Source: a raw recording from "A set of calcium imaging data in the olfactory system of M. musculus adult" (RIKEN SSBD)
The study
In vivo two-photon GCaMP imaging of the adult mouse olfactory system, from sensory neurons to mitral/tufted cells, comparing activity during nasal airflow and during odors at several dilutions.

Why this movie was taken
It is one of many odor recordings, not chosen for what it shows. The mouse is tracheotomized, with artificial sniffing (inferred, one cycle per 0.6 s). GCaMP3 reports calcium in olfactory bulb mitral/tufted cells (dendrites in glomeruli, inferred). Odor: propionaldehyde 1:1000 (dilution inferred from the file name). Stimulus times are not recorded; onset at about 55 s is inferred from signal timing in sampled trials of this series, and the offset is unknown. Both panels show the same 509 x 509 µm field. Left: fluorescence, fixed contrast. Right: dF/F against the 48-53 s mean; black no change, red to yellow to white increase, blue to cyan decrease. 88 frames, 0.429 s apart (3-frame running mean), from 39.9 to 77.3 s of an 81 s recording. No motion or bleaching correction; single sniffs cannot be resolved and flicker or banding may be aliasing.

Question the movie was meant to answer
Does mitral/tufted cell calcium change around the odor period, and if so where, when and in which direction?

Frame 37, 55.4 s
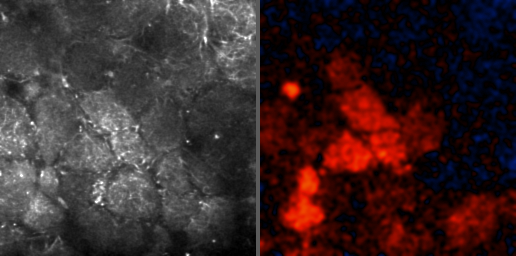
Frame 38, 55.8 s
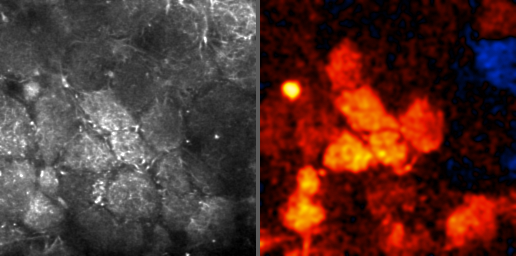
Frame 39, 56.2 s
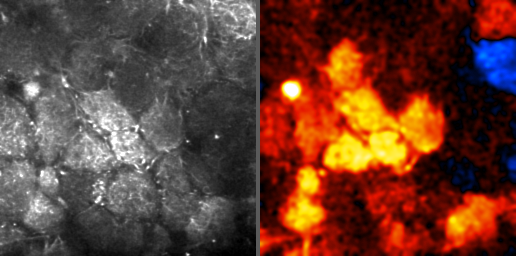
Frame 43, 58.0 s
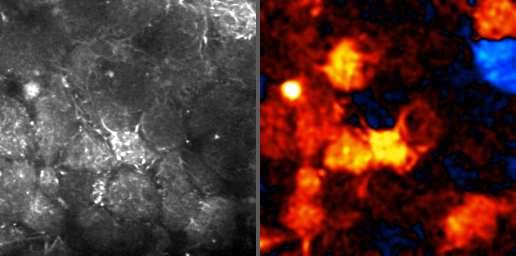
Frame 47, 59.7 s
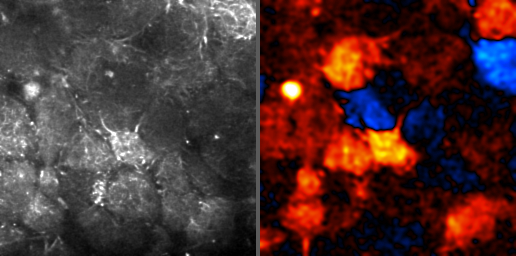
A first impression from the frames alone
Neighbouring glomeruli rise almost together, then take three different courses while odor is probably still present. Seen: the three central glomeruli rise in the same step (55.4 s) to similar levels, and the dim one follows one step later. By 58.0 s the uppermost is already below reference and the dim one has lost most of its rise, the third central one has partly declined, and the brightest stays near double its reference. Known: one glomerulus's mitral/tufted cells share one receptor's input, so adaptation and local inhibition can differ between channels. Inference: similar initial drive is turned into dissimilar output within about 2 s, so the early and late odor maps differ. It is unclear whether sensory adaptation, feedback inhibition or inhibition from the sustained neighbour causes this.

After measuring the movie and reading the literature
Neighbouring smell units start together, then part ways
When one mouse was given one odor, four neighbouring relay units in its olfactory bulb switched on together, but within about two seconds two fell back towards or below their starting level while two stayed on, in both recordings examined.

What cannot be tested comes first: no sensory input was imaged, valve times and dilutions are missing, and only two trials of one field in one animal exist. The cause of the divergence is open.

What is seen is solid. Propionaldehyde raises mitral/tufted calcium in adjoining glomeruli within one scan, then they separate. At 56.2 s the uppermost, left, brightest and dim glomeruli stand at 92, 109, 113 and 84%; at 57.9 s at 0, 76, 102 and 17%; at 61.8 s at -25, 43, 71 and -15%. Baseline scatter is 2-3%. The course class repeats in 4 of 4 glomeruli in 2 of 2 trials; among 7 strongly driven areas, 2 are lost and 5 sustained in both. The dim glomerulus's one-step lag is not supported, and the uppermost reaches reference at 57.9 s before falling below it.

The processing cannot create this. The 3-frame mean blurs timing but acts equally on all glomeruli; a wrong detector offset leaves signs and ranking unchanged from 57.9 s, though it alters how similar the peaks look. Image shift is small and the changes respect glomerular borders. The 48-53 s reference sets what counts as 'below'. The excerpt runs past the shared fall near 68 s, which makes an early odor end unlikely, although slow northern areas outlast that fall.

Why they diverge is inference. Similar peaks do not prove similar drive, so 'similar input, dissimilar output' is not shown. The two lost glomeruli are not released when the odor and their active neighbours stop, whereas one glomerulus suppressed from onset is. I had read that as evidence against a brake from the neighbours. It is weaker than it looked: a post-odor undershoot is widespread, another onset-dipping area is not released, suppression is deeper near the brightest neighbour, and lost neighbour light probably adds to the deepening. Adaptation of each glomerulus's own drive remains my first choice at about 50%, then intraglomerular inhibition, then lateral inhibition.

The result is largely expected. PMC8059884 already reports adapting, sustained and biphasic glomeruli for one odor, patterns that decorrelate over the first sniffs, and mitral/tufted calcium that follows glutamate input. PMC8474650 adds output diversity made in the bulb. What is left is a clear example, with a weak lead about two kinds of suppression. The source article was unavailable; its Figure S4 may show this field. Terminal imaging in this field, with logged valves and dilutions, would decide the cause.

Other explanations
1. Intraglomerular or presynaptic inhibition as the main cause: about 27%. For: bulb-added adaptation in PMC8474650; blockers modestly reduce adaptation in PMC8578712. Against: GABA_B block there changes gain, not inhalation-linked dynamics. Not separable here.

2. Lateral inhibition from sustained neighbours as the main cause: about 15%. For: they are adjacent, and suppression is deeper in the part of the uppermost nearest the brightest (-32/-29% against -20/-16% far away at 60-66 s), although depth in focus or uneven baseline could also give that. Against: 0 of 2 glomeruli release at offset in 2 of 2 trials, while the NE glomerulus suppressed from onset does (+39% in both). This is weak: the comparison is one glomerulus, another onset-dipping area (24, -6 to -14%) also shows no release, and the common undershoot could hide one.

3. Odor ended near 57 s and the rest is decay: under 2%, because most strongly driven glomeruli stay raised and fall together near 68 s.

4. Motion, focus, bleaching, saturation, display scaling, averaging or detector offset create the divergence: under 2%.

5. Indicator, depth or cell-type differences: about 4%. Slow indicator decay cannot give a drop below baseline, but which cells are labelled is not known.

6. Depolarization block of sensory neurons: a sub-case of the best explanation, untestable without dilutions.

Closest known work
PMC8059884 (Moran et al. 2021, opened): nearest. Same: glomeruli given one odor show transient, sustained, facilitating, biphasic (3.5% of pairs) and suppressed (7.2%) courses under artificial inhalation; the pattern across glomeruli decorrelates from the second 387-ms bin; M/T calcium follows glutamate; below-baseline M/T responses often co-occur with reduced glutamate. Differs: shorter odors, other odorants, glutamate and jRGECO1a imaging. Left as new: only the example, adjoining glomeruli with propionaldehyde for about 12 s, and their behaviour at offset.

PMC8474650 (opened): heterogeneous M/T output adaptation with types not seen in the input; mainly repeated pulses.

PMC8578712 (opened): blockers modestly change adaptation across inhalations.

PMC4585128 (opened): 30-s odor habituates later M/T glomerular responses, attributed to reduced peripheral input; tests later pulses.

PMC11908152 (opened): excitation and suppression across M/T glomeruli with concentration, inhibition model; not time course.

PMC6666444 (Lecoq et al. 2009; tried, not available): known only from citations.

PMC6597857 (not opened, abstract): inhalation-linked dynamics by cell type.

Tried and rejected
Odor ended early: rejected by the shared fall near 68 s, though slow northern areas do not share it. Motion, saturation, bleaching as cause of the divergence: rejected. Detector offset: cannot change the signs or ranking from 57.9 s, can change how similar the peaks look. Dim glomerulus one frame later: not supported. Local neighbour light: probably adds to the deepening at offset, so I do not read the deepening as biology. 'No release means no lateral inhibition': weakened by the common undershoot and by area 24. Undoing the running mean accumulates error and was used only near onset. Peak size only moderately predicted later level (pixelwise r = 0.49 and 0.58).

